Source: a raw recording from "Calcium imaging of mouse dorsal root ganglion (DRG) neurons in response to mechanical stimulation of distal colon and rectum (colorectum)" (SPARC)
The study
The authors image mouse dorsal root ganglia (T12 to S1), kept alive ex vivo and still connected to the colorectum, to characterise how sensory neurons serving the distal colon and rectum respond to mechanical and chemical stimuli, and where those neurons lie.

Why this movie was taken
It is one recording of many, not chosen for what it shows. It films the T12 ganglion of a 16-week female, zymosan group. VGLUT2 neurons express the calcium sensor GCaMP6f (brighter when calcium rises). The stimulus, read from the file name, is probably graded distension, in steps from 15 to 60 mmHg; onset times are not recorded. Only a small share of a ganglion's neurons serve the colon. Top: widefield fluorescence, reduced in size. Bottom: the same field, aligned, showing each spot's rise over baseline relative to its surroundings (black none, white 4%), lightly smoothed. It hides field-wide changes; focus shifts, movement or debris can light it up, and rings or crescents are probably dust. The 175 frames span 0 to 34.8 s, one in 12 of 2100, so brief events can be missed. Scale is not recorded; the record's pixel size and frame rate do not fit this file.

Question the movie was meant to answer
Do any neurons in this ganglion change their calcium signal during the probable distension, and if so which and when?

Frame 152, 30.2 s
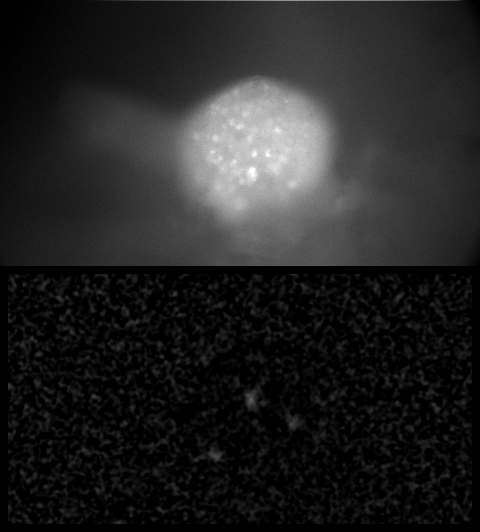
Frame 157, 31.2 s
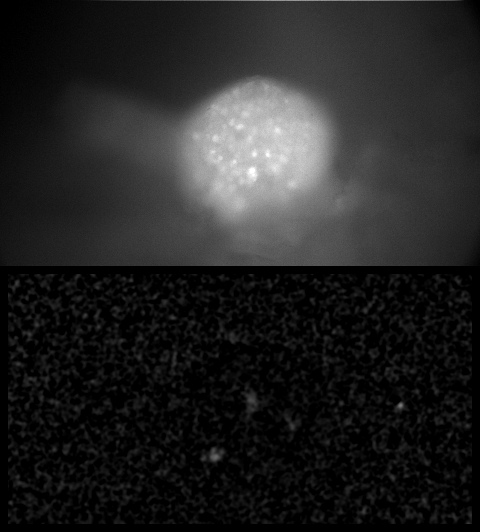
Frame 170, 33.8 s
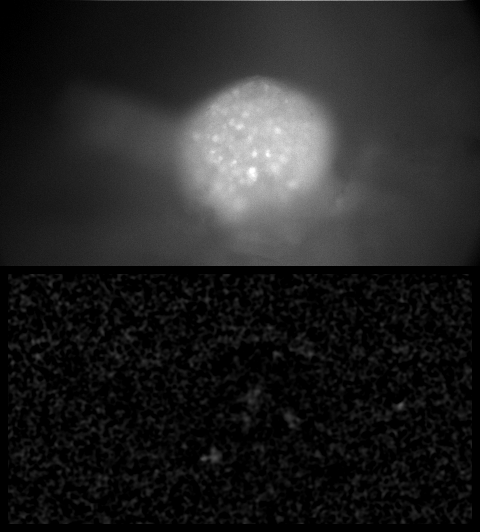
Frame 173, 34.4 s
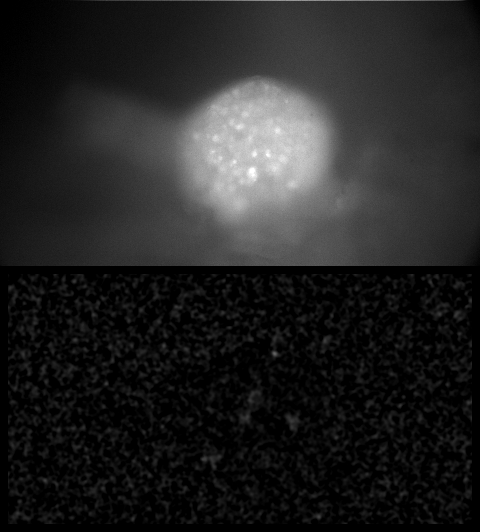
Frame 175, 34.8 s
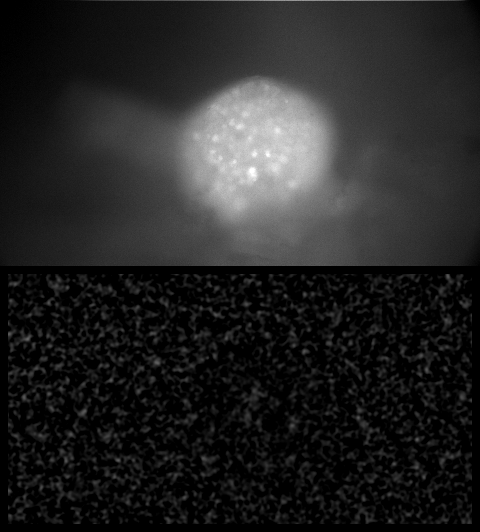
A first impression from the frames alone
Lower neuron gains calcium as the strongest probable distension is released and holds it for about 4 s. Seen: the place is flat at 29.2 s, rises from about 29.6 s as the ganglion slides back, reaches about 1.5% near 31.2 s, holds until about 33.4 s, then roughly halves between 33.8 and 34.4 s. No patch of this size showed there after the three earlier releases, when the tissue lay in nearly the same position. Known: GCaMP6f outlasts a brief spike by only a second or two, so a plateau this long needs repeated spikes or unusually slow clearance. Inference: a stretch-off response, a delayed after-discharge, a muscle contraction after emptying that excites the ending, or chance spontaneous firing. An off-response seen only after the largest step would be an unusual behaviour for a colonic afferent. The place was also active in a shear recording before any tissue shift, which favours spontaneous firing.

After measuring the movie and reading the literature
Neuron's calcium rise at stretch release, probably coincidence
One nerve-cell-sized spot really does brighten for about four seconds just as the last colon stretch appears to end, but this happened in only one of two stretch recordings and much the same spot was also active in another recording before any tissue movement, so firing unrelated to the release is the likeliest, though unproven, explanation.

A neuron-sized patch in the lower T12 ganglion behaves as first described, once. Against its local surround in the raw panel it rises at 29.8 s, holds about 1.3-1.6% until 33.4 s and is near baseline by 34.6 s. The ganglion shifts between 29.6 and 30.0 s, the end of the fourth roughly 5-s displacement. This fits the paper's 15, 30, 45 and 60 mmHg steps, although no pressure trace exists.

Tests missing first: there is no unstimulated recording, no pressure record and only two distension trials, so neither spontaneity nor a link to release can be proved.

The signal is unlikely to be optical. Shift and blur change the ratio by 0.2% at most, and it fades while position and focus stay changed. A slow upward drift precedes it, but 1.26% remains above that trend. Keeping one frame in 12 could hide brief spikes but not create the plateau.

The release link is weak. The patch responds at 1 of 4 releases here and 0 of 4 in the second distension movie of this ganglion, hence 1 of 8, and 1 of 2 top releases. Adding the event's image to the second movie gives 1.08%, against -0.23 +/- 0.12% measured, so it would have been seen if the body there is the same cell. The movies are separate trials: a jerk at 4.6 s and another cell's activity differ.

Nearly the same place is active from 0.2 to 5 s in the shear movie, before any shift. This helps less than it seems: its centre is about 1.5 px away, the neighbouring soma brightens too, and flow onset is unknown. Across both distension movies, 1 of 8 cell-like sites rises just after a release; at about 7% chance each, one such match is unsurprising. Against this, the match is to the strongest release and within 0.2 s, and one other cell half-rises close to the fourth step's start, though it begins earlier.

Decay constants of 0.8 s here and 1.2 s in the shear movie match ordinary GCaMP6f, so the plateau suggests sustained spiking (inference).

I put firing unrelated to the release at about 65%, and an off-response at about 10%. The first reader listed both and leaned to spontaneous firing; that leaning is supported, the off-response is not. The nearest opened paper, PMC11017743, reports spontaneous DRG calcium transients under inflammation. Release responses were not found in the source paper's passages. Nothing secure remains as new.

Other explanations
Off-response or release-triggered firing: about 10%. For: onset timing. Against: 1 of 8 releases and 1 of 2 top releases; activity at nearly the same place without detected movement. Unreliable responses remain possible. 
Delayed after-discharge, high-threshold or muscle-contraction response: about 12%. For: follows the strongest step. Against: no rise during steps 1-4 (0.15, -0.02, 0.09, -0.12%; step 1 is about 2 pixel SDs) and none in Lyr2_2. Contraction is not visible in these data. 
Mechanical excitation of the ganglion or nerve by the shift: about 9%. For: coincides with the shift. Against: a similar shift in Lyr2_2 gave no rise. 
Motion, focus, debris or processing artefact: about 4%. Against: checks. 
Slow clearance after one brief burst: disfavoured; tau 0.84 +/- 0.14 s here and 1.17 +/- 0.27 s in the shear movie.

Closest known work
PMC11017743 (opened by passages), nearest: spontaneous calcium transients in mouse L4 DRG under paw inflammation, silenced by lidocaine. Same: DRG somata active without applied stimulus. Differs: in vivo, GCaMP6s, hind-paw inflammation, with a block test that is absent here. 
PMC7991386 (opened): same preparation; evoked classes only. 
PMC6513768 (opened by passages): same lab and preparation, L5-S1; GCaMP6f returns to baseline in 1-2 s and summates above 0.5 Hz, so a 4-s plateau suggests repeated spikes. 
PMC3791392 (opened by passages): ongoing calcium discharge in colon endings during maintained stretch, with muscle paralysed; no off-response in the passages returned. 
PMC12140901 (abstract only): movement-triggered clustered firing after nerve injury; here one cell, no nerve injury known. 
Left as new: nothing secure; only one unrepeated coincidence with a release.

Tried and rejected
Displacement, shift and blur: too small. Dark speck: its trace does not step up then. Display or projection: the event is in the raw top panel as well as the processed panel. Keeping one frame in 12 cannot create a plateau of about 20 consecutive kept frames, but it can hide brief spikes and limits onset timing to 0.2 s. Reduced size and widefield blur can mix adjacent cells. Slow drift: removed, 1.26% remains. One simultaneous two-plane recording: rejected; frame-level motion correlation was weak and inconclusive. Insensitive Lyr2_2: rejected by injection, if the body seen there is the same cell. Separating target from neighbour in the shear movie: not resolved. The other-ganglion distension movies lacked clean release times. Searches for off, release or after-discharge gave no match in titles and abstracts; this is a limited search.

